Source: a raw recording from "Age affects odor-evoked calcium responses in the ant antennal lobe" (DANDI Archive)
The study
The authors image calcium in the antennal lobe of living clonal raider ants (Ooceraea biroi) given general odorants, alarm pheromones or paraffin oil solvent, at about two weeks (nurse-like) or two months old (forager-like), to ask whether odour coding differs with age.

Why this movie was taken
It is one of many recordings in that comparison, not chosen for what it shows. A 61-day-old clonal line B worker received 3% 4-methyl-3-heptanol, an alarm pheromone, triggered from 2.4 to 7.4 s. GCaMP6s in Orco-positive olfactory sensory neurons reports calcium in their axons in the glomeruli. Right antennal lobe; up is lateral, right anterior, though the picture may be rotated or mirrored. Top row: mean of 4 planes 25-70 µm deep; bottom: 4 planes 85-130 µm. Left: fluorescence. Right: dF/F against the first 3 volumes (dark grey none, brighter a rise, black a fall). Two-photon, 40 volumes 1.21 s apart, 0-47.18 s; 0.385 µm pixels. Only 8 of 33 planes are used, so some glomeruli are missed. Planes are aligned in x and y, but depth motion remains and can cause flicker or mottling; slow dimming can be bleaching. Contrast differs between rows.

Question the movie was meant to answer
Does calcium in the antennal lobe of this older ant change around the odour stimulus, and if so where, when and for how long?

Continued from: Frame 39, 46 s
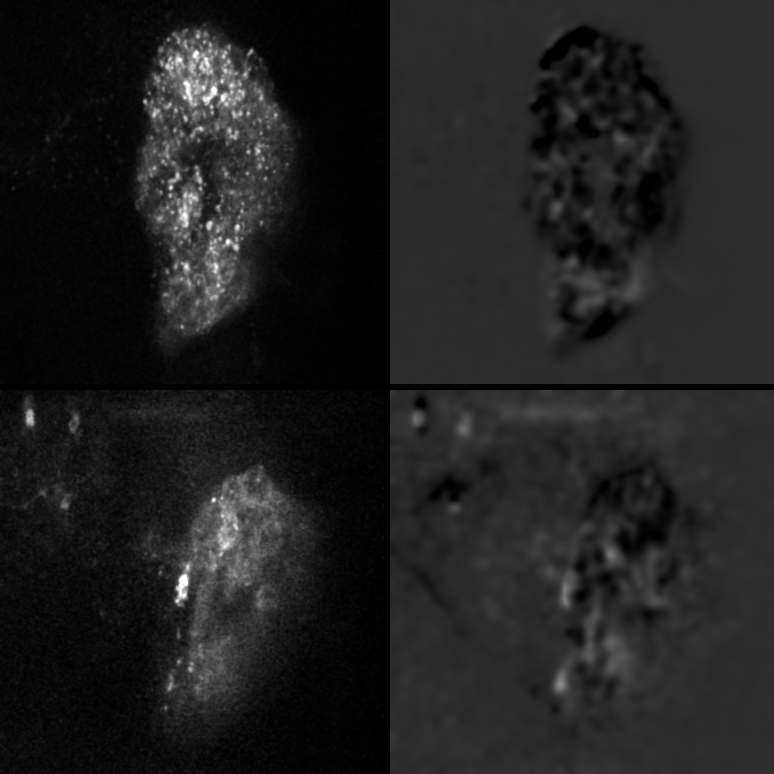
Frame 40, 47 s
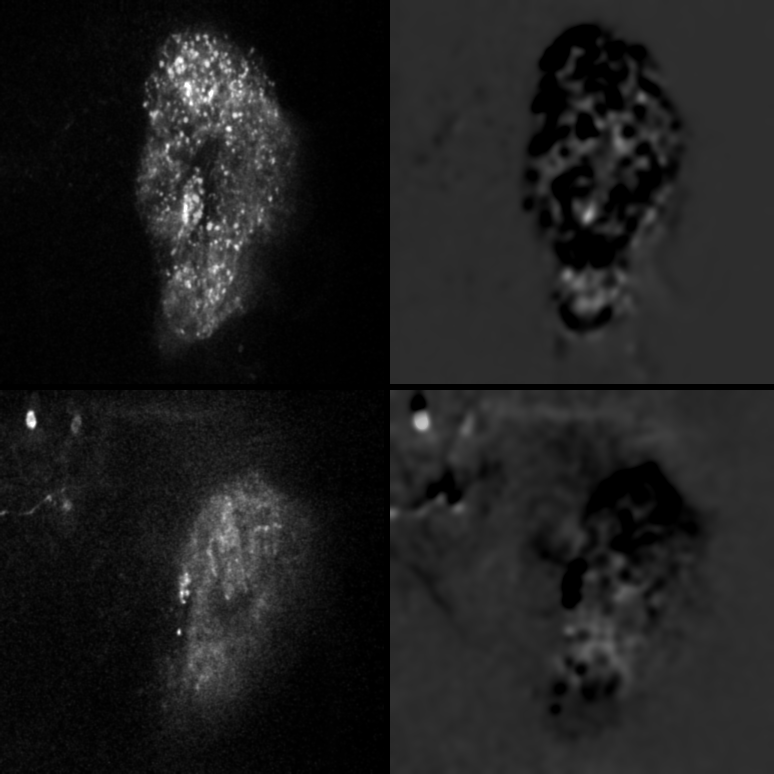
The ant's brain is displaced again in this last volume, so the settling at 46 s was only a pause. The single intense body and thin process lateral to the deep lobe return, while the bright puncta along the deep posterior edge fade and the lateral rim turns into a solid loss. The lobe now looks almost the same as at 39, 44 and 45 s, and much less like the larger lurch at 36-38 s. This suggests that the brain moves repeatedly between two nearby positions, perhaps with head muscle or gut contractions.

In the superficial lobe, the mid-lobe glomerulus regains its compact ring of axon terminals and a small gain amid widespread losses. Its tracking of the displacement again argues against calcium. The deep anterior glomerulus is no longer distinct, so its resting state cannot be checked.

Overall, this ant gives one probable response, in that glomerulus from about 8 to 34 s, and a weaker possible one at the superficial anteromedial margin over the same period. Movement blurs the height and shape of both, but a repeat pheromone trial in this ant raises matching sites, and a paraffin oil trial shows no sustained gain there. Odour-evoked calcium is therefore the better explanation, although the late onset is unexplained and further sparse or unsampled input remains possible.

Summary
Orco-positive sensory neurons carry odour signals from the antenna to glomeruli in the antennal lobe. Spikes there admit calcium, which triggers transmitter release and which GCaMP6s reports. Before odour, the axons show resting fluorescence, mostly in puncta that are probably varicosities. No clear response appears during the 2.4-7.4 s trigger. At about 8 s, one compact glomerulus near the deep lobe's anterior edge brightens to nearly 50% above baseline. It peaks at about 75% near 15 s, holds near 35% at 18-21 s, rises again at 23-25 s, fades to 20-25% at 33-34 s and is near baseline at 35 s. Sustained receptor neuron firing probably produces this, with tissue drift shaping the peaks. A superficial anteromedial gain of about 20-50% begins at the same time and may be a second glomerulus, though that margin also moves. Between 35 and 36 s the brain lurches. It then moves irregularly, partly recoils at 39 s, nearly realigns at 46 s and shifts again at 47 s, so late losses and gains mostly report tissue position.

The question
Probably yes, in one deep anterior glomerulus, from about 8 to 34 s, with the clearest gain at 15 s in both raw fluorescence and dF/F. The onset is about 6 s after the trigger and drift overlaps the course, so this movie alone does not prove an odour response. Other recordings support it: in a repeat pheromone trial in this ant, the matching glomerulus is raised by 8 s, peaks at about 15 s and stays raised for over 15 s more, while with paraffin oil the nearest matching structure shows no lasting gain, although the depths may not match exactly. The superficial anteromedial site behaves similarly but less cleanly. There is no sign of lobe-wide activation. Frames from 36 s cannot establish late activity or inhibition. Unsampled glomeruli may have responded, two other ants of this age showed no equally clear spot in these planes, and one ant cannot address age.

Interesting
1. The glomerulus stays raised for over 25 s after the trigger. Receptor neurons might keep firing, or pheromone might linger. Confidence is moderate that calcium is raised, because the gain recurs in a second trial, and low for the cause. Measuring vapour at the antenna, with a calcium-insensitive red reference in the same axons, would separate firing, lingering odour and drift.

2. Sensory terminals form rings in the deep anterior glomerulus at 15 s and a mid-lobe glomerulus at 39-42 and 47 s. Axons may occupy mainly the glomerular rim, as most do in honeybees [PMC3807565], leaving the core to other neurites. Confidence is moderate for the rings, low for this layering, because section depth alters their shape. Fixed, high-resolution stacks with synaptic and projection-neuron labels would test it.

3. After a larger lurch at 36-38 s, the brain returns to nearly the same displaced position at 39, 44-45 and 47 s. Head muscle or gut contractions could push it. Confidence is high for movement, low for cause or any link to alarm. Filming the muscles and gut during pheromone and solvent trials would help.

